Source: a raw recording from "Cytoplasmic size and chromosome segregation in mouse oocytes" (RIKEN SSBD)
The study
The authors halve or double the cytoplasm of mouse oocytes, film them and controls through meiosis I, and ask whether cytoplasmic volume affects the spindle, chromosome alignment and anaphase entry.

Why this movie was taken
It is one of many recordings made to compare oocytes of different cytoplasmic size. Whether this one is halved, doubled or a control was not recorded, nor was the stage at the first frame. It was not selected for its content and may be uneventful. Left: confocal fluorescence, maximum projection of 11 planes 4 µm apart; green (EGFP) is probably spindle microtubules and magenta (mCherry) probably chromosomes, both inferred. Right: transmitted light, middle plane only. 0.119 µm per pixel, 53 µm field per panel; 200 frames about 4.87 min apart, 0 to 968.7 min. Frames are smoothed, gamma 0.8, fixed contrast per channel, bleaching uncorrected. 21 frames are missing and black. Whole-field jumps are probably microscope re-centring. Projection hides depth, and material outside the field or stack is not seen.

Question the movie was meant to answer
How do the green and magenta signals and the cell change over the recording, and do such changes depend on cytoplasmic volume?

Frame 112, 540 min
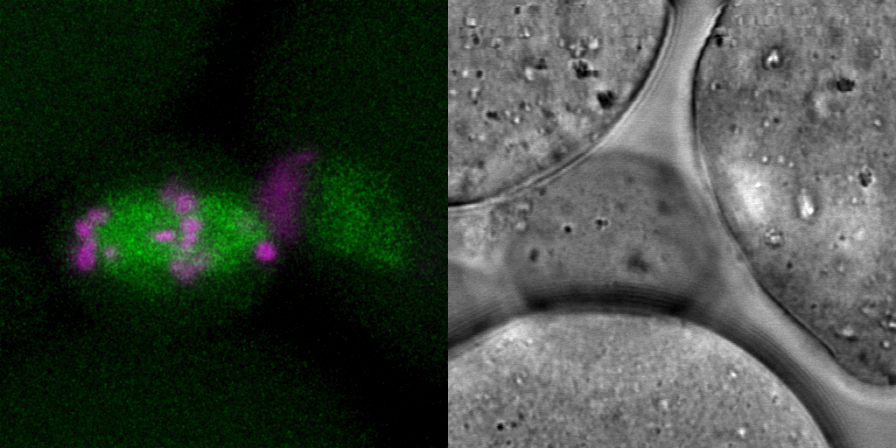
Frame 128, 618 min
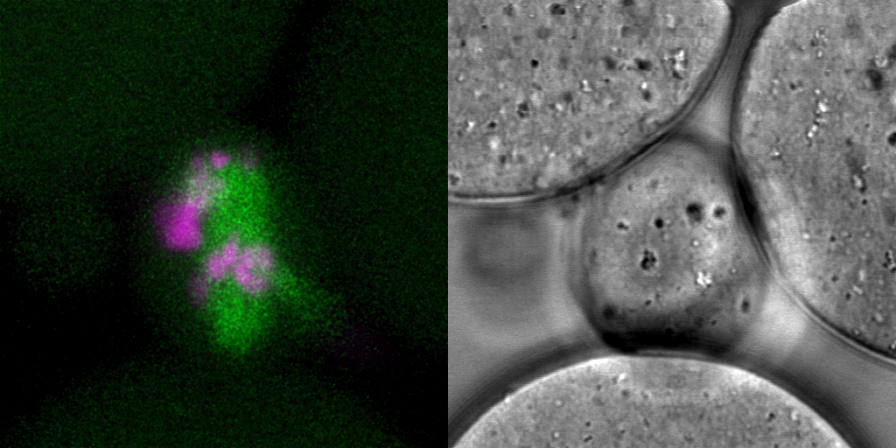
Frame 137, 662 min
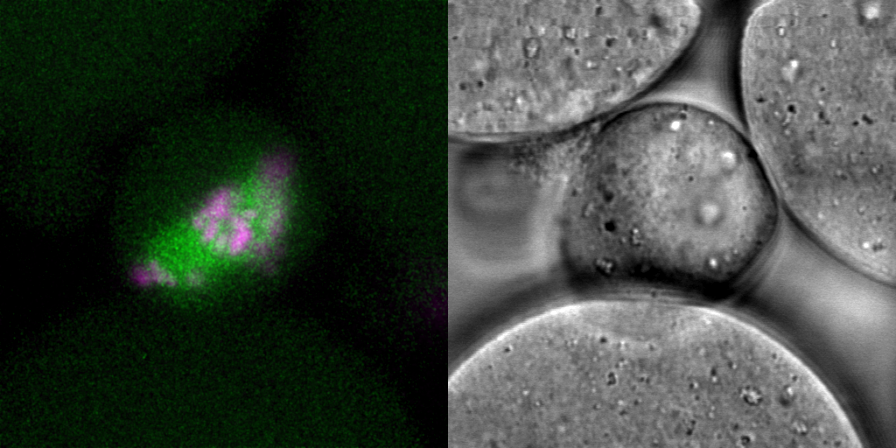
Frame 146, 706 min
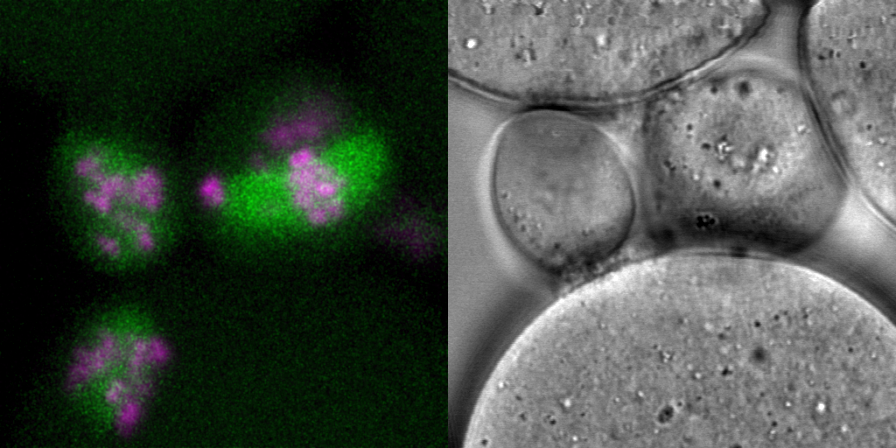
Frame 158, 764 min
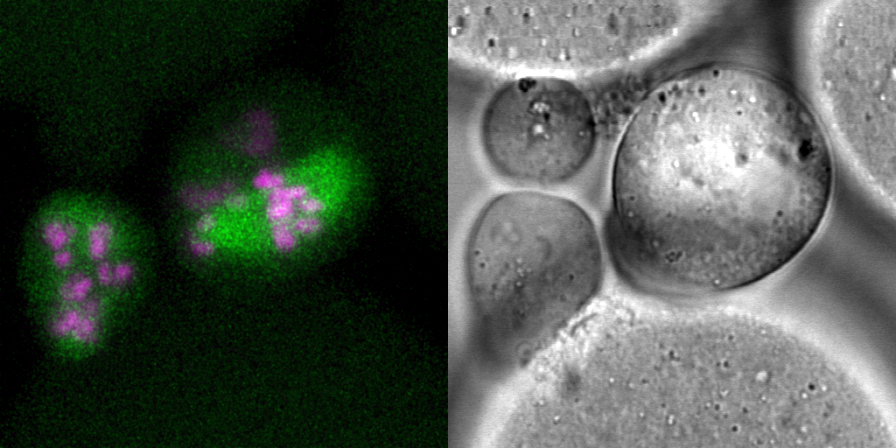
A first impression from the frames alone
Polar body holds a bipolar spindle for about seven hours with chromosomes stranded at one pole. Seen: after anaphase I the polar body builds a bipolar spindle (elongated by about 501 min, central band by 526-531 min). It keeps a length of about 20-24 µm to 969 min without anaphase. Chromatin sits at both poles at 526-565 min, then as a compact body or V-shaped pair at one pole from 691 min to the end. Known: first polar bodies often degenerate or stay poorly organised, and oocytes arrest at metaphase II through APC/C inhibition. Inference: the polar body may inherit a working metaphase II-type arrest, or unattached kinetochores may hold the checkpoint on. Stable polar chromosomes beside a persistent central band suggest failed congression rather than general collapse. The V shape could also be one dyad with splayed sisters.

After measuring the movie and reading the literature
Polar body spindle keeps some chromosomes off-centre
The small cell shed by a dividing mouse egg cell built a two-ended spindle and held it for nearly eight hours without dividing, while a few of its chromosomes stayed at one end instead of joining the rest in the middle; one other polar body in the same study looked similar for its last hour and a half.

A mouse oocyte enters meiosis II directly after meiosis I and waits in metaphase. Here its first polar body can be followed for nearly eight hours.

What the claim lacks comes first. No kinetochore, checkpoint or cell-cycle marker was imaged, so the cause of the arrest is untested. The pattern of a plate plus chromosomes stranded at a pole is seen in 2 of 4 polar bodies, and lasts for hours in one. The other two have scattered chromosomes without a plate. A sharpness test meant to separate the cell's own chromosomes from an overlapping neighbour's found no difference.

In the focal cell the observation mostly stands. A midbody identifies it as the polar body. Its spindle grows from 11-13 to 20 µm between frames 98 and 110, then stays at a median of 19.6 µm with steady green signal and no anaphase. A plate holds about 72% of the chromatin within a quarter of the axis, while one end keeps about 15%, in 55 of 55 measured frames. An aligned metaphase I spindle of similar length scored none in 32 frames.

The timing needs correcting. Chromatin first lies at both poles, and pole identity is lost between frames 130 and 132. One-pole stranding that can be tracked lasts 5.5 h, not seven. This is a maximum projection, and a neighbour's anaphase chromosomes do cross the polar body from frame 112. They cannot explain stranding already visible at frames 104-110, but they could add to some later frames. Fixed contrast and gamma make the 15% approximate.

In L17 a tight plate with chromatin at both ends was seen in 15 of 15 measured frames, over about 93 min to the end of filming. L6 does not repeat it. L6's oocyte cleared its own polar chromosomes by frame 120, but as its polar body has no plate this is not a matched comparison. The L17 oocyte measurement failed.

The best reading is an M-phase polar body with incomplete congression, probably in a metaphase II-type arrest. The nearest opened paper, PMC4418673, describes a first polar body dividing after Cdk1 inhibition, which fits. Checkpoint signalling, decline of the polar body, and confinement of a long thin spindle all remain open.

The source abstract does not mention polar bodies; its full text was not available. What may be new is a live record of persistent polar body misalignment, essentially one long case and one short one, with treatment unknown.

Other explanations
1. Checkpoint arrest by polar kinetochores: about 20% as main cause of no anaphase. For: off-plate chromosomes persist. Against: metaphase II arrest predicts the same. Not testable here.
2. Projection overlap by another cell's chromatin: about 10% for the stranded signal. For: overlap is real from frame 112, and the sharpness test does not separate the two. Against: stranded chromatin is present at frames 104-110, before the overlap; it follows the spindle tip for 5.5 h; L17 shows a case without visible overlap.
3. Tilted plate or projection of a short spindle: under 5% in the focal cell. For: oblique oocyte spindles do give end signal. Against: the focal spindle is 20 µm long with a separate plate holding 72% of chromatin.
4. Declining polar body, light damage or culture effect: about 30% as contributor. For: two of four polar bodies are disordered. Against: focal spindle length and intensity do not decline.
5. Single chromatids or one splayed dyad at the pole: about 15%; unresolved.
6. The size treatment or an enlarged polar body: treatment not recorded, untestable.

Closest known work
NEAREST OPENED: PMC4418673 (selected passages). Mouse oocytes; a first polar body divided again when flavopiridol was added after metaphase II. Same: an undivided polar body able to divide. Differs: drug-treated; no long filming or stranded chromosomes in the passages read. Left as new: a live record of how chromosomes sit on a polar body spindle for hours.
PMC7253481 (opened, a check, passages): meiosis II cytoplasm supports fast bipolar spindle formation; oocytes, not polar bodies.
PMC3256179 (opened, a check, passages): equal daughters after cAMP elevation; nothing on polar body congression in the passages read.
PMC3179692 (opened, a check, only an abstract passage returned): polar bodies 'designed for apoptosis'.
PMC12800424 (opened, a check, passages): DNA-to-cytoplasm ratio in embryos.
Not opened: PMC12457643, PMC12214816 (abstracts only).

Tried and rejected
Withdrawn: the claim that all three polar bodies show stranding (L6 is scatter); that the stranded chromatin is sharper than the overlap (a check shows no difference); that a sister comparison generally holds. Threshold dependence was tested and rejected. Frames 114-129 were judged by eye because the overlapping midzone merges with the spindle. Meiosis II measurements of the L17 and focal oocytes failed: short or fragmented segments, twice tried for L17. Polar body diameter is by eye. A check failed on an import; the box percentiles in a check gave nothing useful. Ten searches found no paper on polar body congression.

